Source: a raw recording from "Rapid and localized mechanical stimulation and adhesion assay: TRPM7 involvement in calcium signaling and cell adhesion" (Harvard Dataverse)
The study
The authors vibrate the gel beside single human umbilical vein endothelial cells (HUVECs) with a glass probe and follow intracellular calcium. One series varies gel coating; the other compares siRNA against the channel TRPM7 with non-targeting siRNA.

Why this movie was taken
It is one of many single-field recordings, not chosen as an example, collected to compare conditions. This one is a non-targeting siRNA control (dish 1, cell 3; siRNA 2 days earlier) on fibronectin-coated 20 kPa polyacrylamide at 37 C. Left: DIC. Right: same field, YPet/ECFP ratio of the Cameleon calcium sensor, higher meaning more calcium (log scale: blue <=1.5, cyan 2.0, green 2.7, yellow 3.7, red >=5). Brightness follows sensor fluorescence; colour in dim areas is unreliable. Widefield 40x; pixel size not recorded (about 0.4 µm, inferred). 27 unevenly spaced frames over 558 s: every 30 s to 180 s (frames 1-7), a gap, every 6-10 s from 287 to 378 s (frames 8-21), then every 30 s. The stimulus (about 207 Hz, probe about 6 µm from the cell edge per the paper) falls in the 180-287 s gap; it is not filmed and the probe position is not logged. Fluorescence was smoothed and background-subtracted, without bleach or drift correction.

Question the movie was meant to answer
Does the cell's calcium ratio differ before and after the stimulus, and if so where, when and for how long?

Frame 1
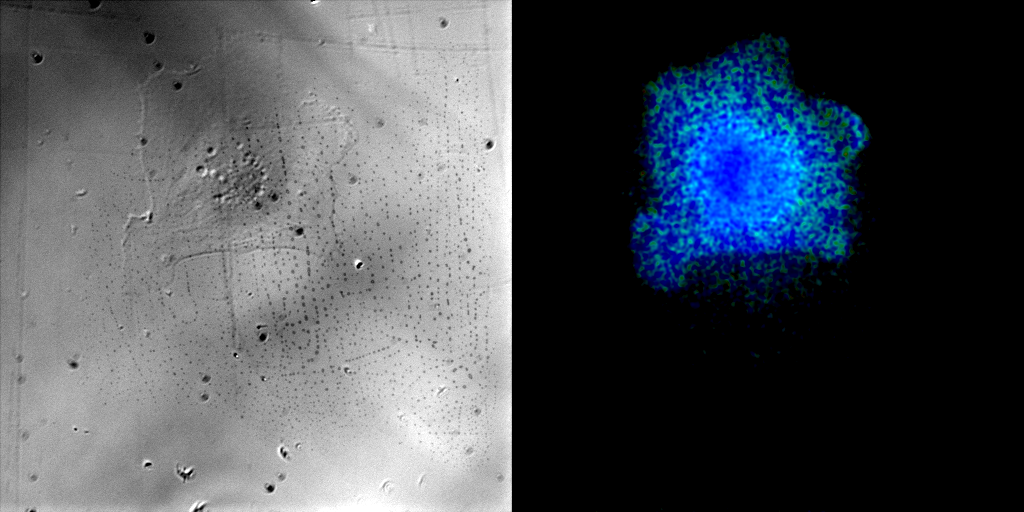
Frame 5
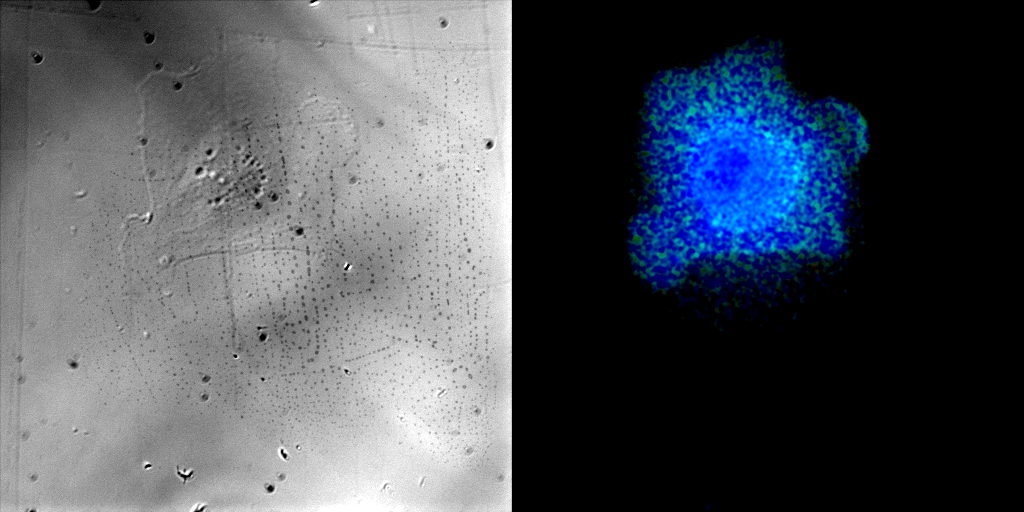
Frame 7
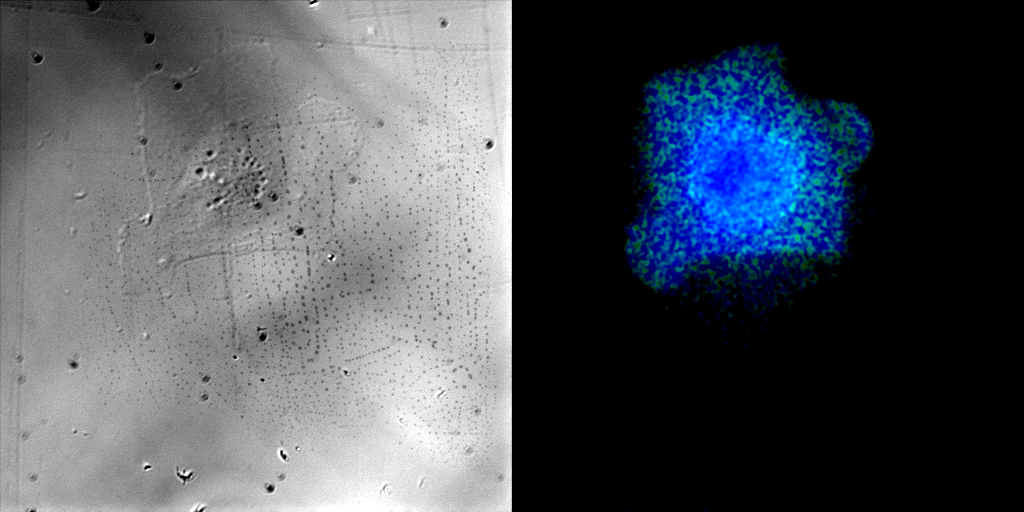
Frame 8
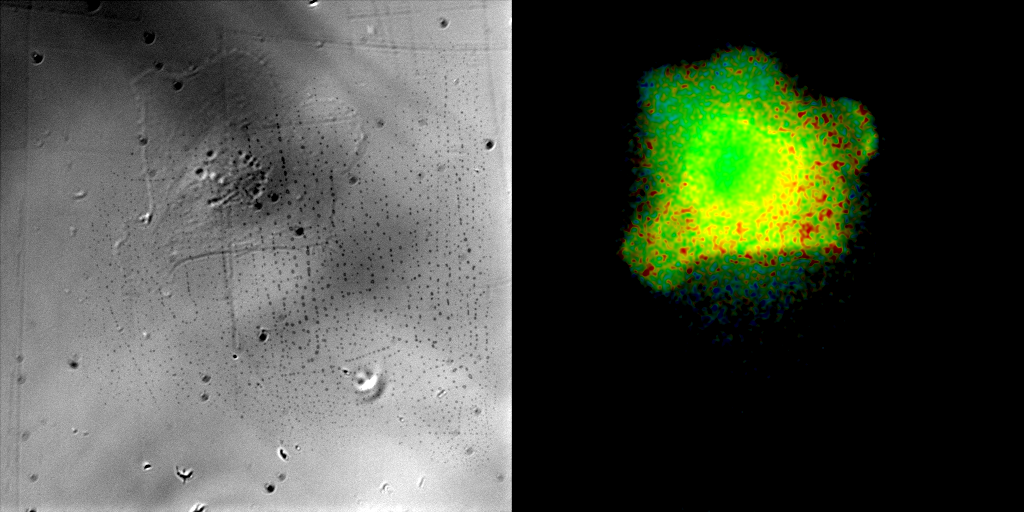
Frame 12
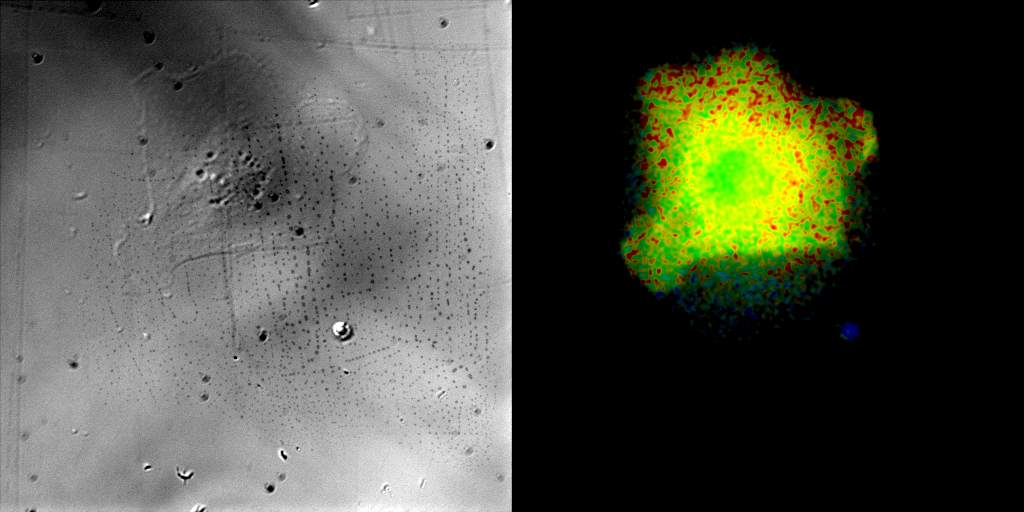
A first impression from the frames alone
Calcium is still spreading across the cell when filming resumes after the stimulus. Seen: in frame 8 the lower margin, both lower corners and the right side already have a high Cameleon ratio, while the upper and upper-left margin lags (about 2.8 against 3.6 in the notes). In frame 9, about 6 s later by the logged intervals, the lag is gone. Known: a wave that fills a cell in seconds usually needs regenerative ER release, while a uniform stretch-driven influx need not have a front. Inference: the front runs from the lower side upward. Catching it in transit means the cell-wide rise began late in the gap, so it either started just before filming or followed vibration with a delay or as a second event. Two frames, and ratio channels possibly taken in sequence, limit the claim.

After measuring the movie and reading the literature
Calcium still crossing a vibrated cell at restart
When filming resumed after the gel beside one blood-vessel cell was vibrated, calcium was already high on the cell's lower side and still rising on its upper side, and about 6 seconds later it was about equally high everywhere; relay by the cell's own stores would explain this but was not tested here.

No test here can identify the mechanism: there was no blocker, the stimulus was not filmed and the probe's position was not logged. What follows is one cell and one frame in transit.

When filming resumed after the gel beside this endothelial cell was vibrated, calcium had not risen equally. The lower side stood at a ratio of about 3.5, near its later peak; the upper margin was at about 2.8, roughly 55% of its eventual log rise. About 6 s later the upper margin reached 4.0 and the gradient was gone. The lag is unchanged in the brightest pixels, absent in baseline frames, echoed in raw brightness, and not due to drift, smoothing or colour decoding. The first reader's observation holds, with an axis mainly from bottom to top. Sequential exposure of the two channels blurs the exact values but cannot make the gradient.

Spreading of calcium already present cannot fill the cell this fast: simulated spread, even with a saturating sensor, leaves the top at 3.25 or less. In another cell slow spread does fit. So calcium was added far from the near side. Relay through internal stores is the likeliest reason, because the same group showed in 2011 that whole-cell responses in this preparation depend on phospholipase C and stores. Direct but slower stretch entry, or a signal outside the cell, would also add calcium there and remains possible.

The calcium then falls everywhere together, half-decay differing by about 1.3 s. The apparent overshoot of the far side nearly disappears in bright pixels, so I do not claim it.

Was the rise late or delayed? The paper says imaging resumed immediately, a few seconds after the stimulus, so no delayed event is needed. Two facts cut the other way. The near side here is still rising slightly, whereas in 4 of 7 stimuli it is already falling. And another control cell shows a stimulus-free whole-cell rise from a different side. A delay of seconds is not excluded.

Across the main and five other movies, the first frame after the stimulus is clearly polarised for 6 of 7 stimuli. The far side is still rising in 3 of 7. Rapid filling to an equal level occurs in 1 of 7, this cell. Polarity is thus the common finding; a fast crossing is not.

The source paper reports a stronger response near the probe and measures only there. The 2011 paper (PMC3203865) reported global responses and may plot the lag in Fig 2A, which I could not view. A HUVEC chain wave of about 17 um/s agrees with a crossing of a few seconds. What is left as new is only the timing in one cell.

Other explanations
1. Direct stretch-driven influx everywhere, slower where strain is weaker (about 15%). For: graded strain; adds calcium far away without any relay, so the diffusion test does not exclude it. Against: equal end height on the far side; 2011 report of signals more than 50 um away where stretch was minimal.
2. ATP or another mediator spreading outside the cell (about 12%). For: a rounded body appears at the lower right during the gap, so debris or damage is possible. Against: no direct evidence. Cannot be separated in a single-cell movie.
3. Delayed or second event, a question of timing and compatible with store release (about 20%). For: NONTARG-D2-C6 has a whole-cell rise from another side about 240 s after its stimulus, with none logged; the near side here is still rising. Against: immediate resumption; 6 of 7 stimuli are polarised in the first frame.
4. Donor and acceptor exposed in sequence (under 3% as sole cause). A lag cannot create a spatial gradient in a cell rising synchronously, but it makes the frame-8 values at the top inexact.
5. Dim pixels, background, drift or focus (under 2%). Brightest-mask fit unchanged; baseline and frame 9 flat.
6. Sensor saturation making end heights look equal (about 10%, contributor only). Against: the sensor exceeds 5 in NONTARG-D2-C6. It does not create the frame-8 lag.

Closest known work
Nearest: PMC3203865 (opened; same group, 2011). Same cell type, sensor and vibrated gel. 80% of control responses were global and 20% local; thapsigargin and U73122 gave mostly local responses, EGTA abolished most, and Gd3+, streptomycin, ML-7 and CytoD reduced global ones. Fig 2A's caption lists time courses for closer, middle and farther regions, so a lag may already be plotted. Differs: horizontal vibration, no siRNA, no front timing in the text read. Left as new: only the timing of one cell's far-side lag, about one frame interval, with synchronous decay.

PMC3531288 (opened): mechanically triggered waves along HUVEC chains at about 17 um/s, at which about 84 um (inferred scale) takes about 5 s. Differs: between cells.

PMC4337650 (found, not opened): laser-tweezer force triggers ER release in mesenchymal stem cells.

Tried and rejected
Dim-pixel artefact: rejected by masks. Drift: at most 0.1 px. DIC shading changed over the gap but not between frames 8 and 9. Spatial smoothing (1.5 px) and decoding cannot make a 200-px gradient present in one frame only. Far-side overshoot: withdrawn, nearly absent in brightest pixels. Rigid travelling pulse: not supported, decay synchronous. Passive diffusion: rejected for this cell, including with a saturating sensor. A TRPM7 effect on spread: withdrawn, since it rested on one cell and the other TRPM7 movie does not show slow spread. Probe position from the rounded body: not used, it drifts like loose debris. Wave speed: not fitted, one frame only. First plane-fit script failed on missing values, rerun in a check.

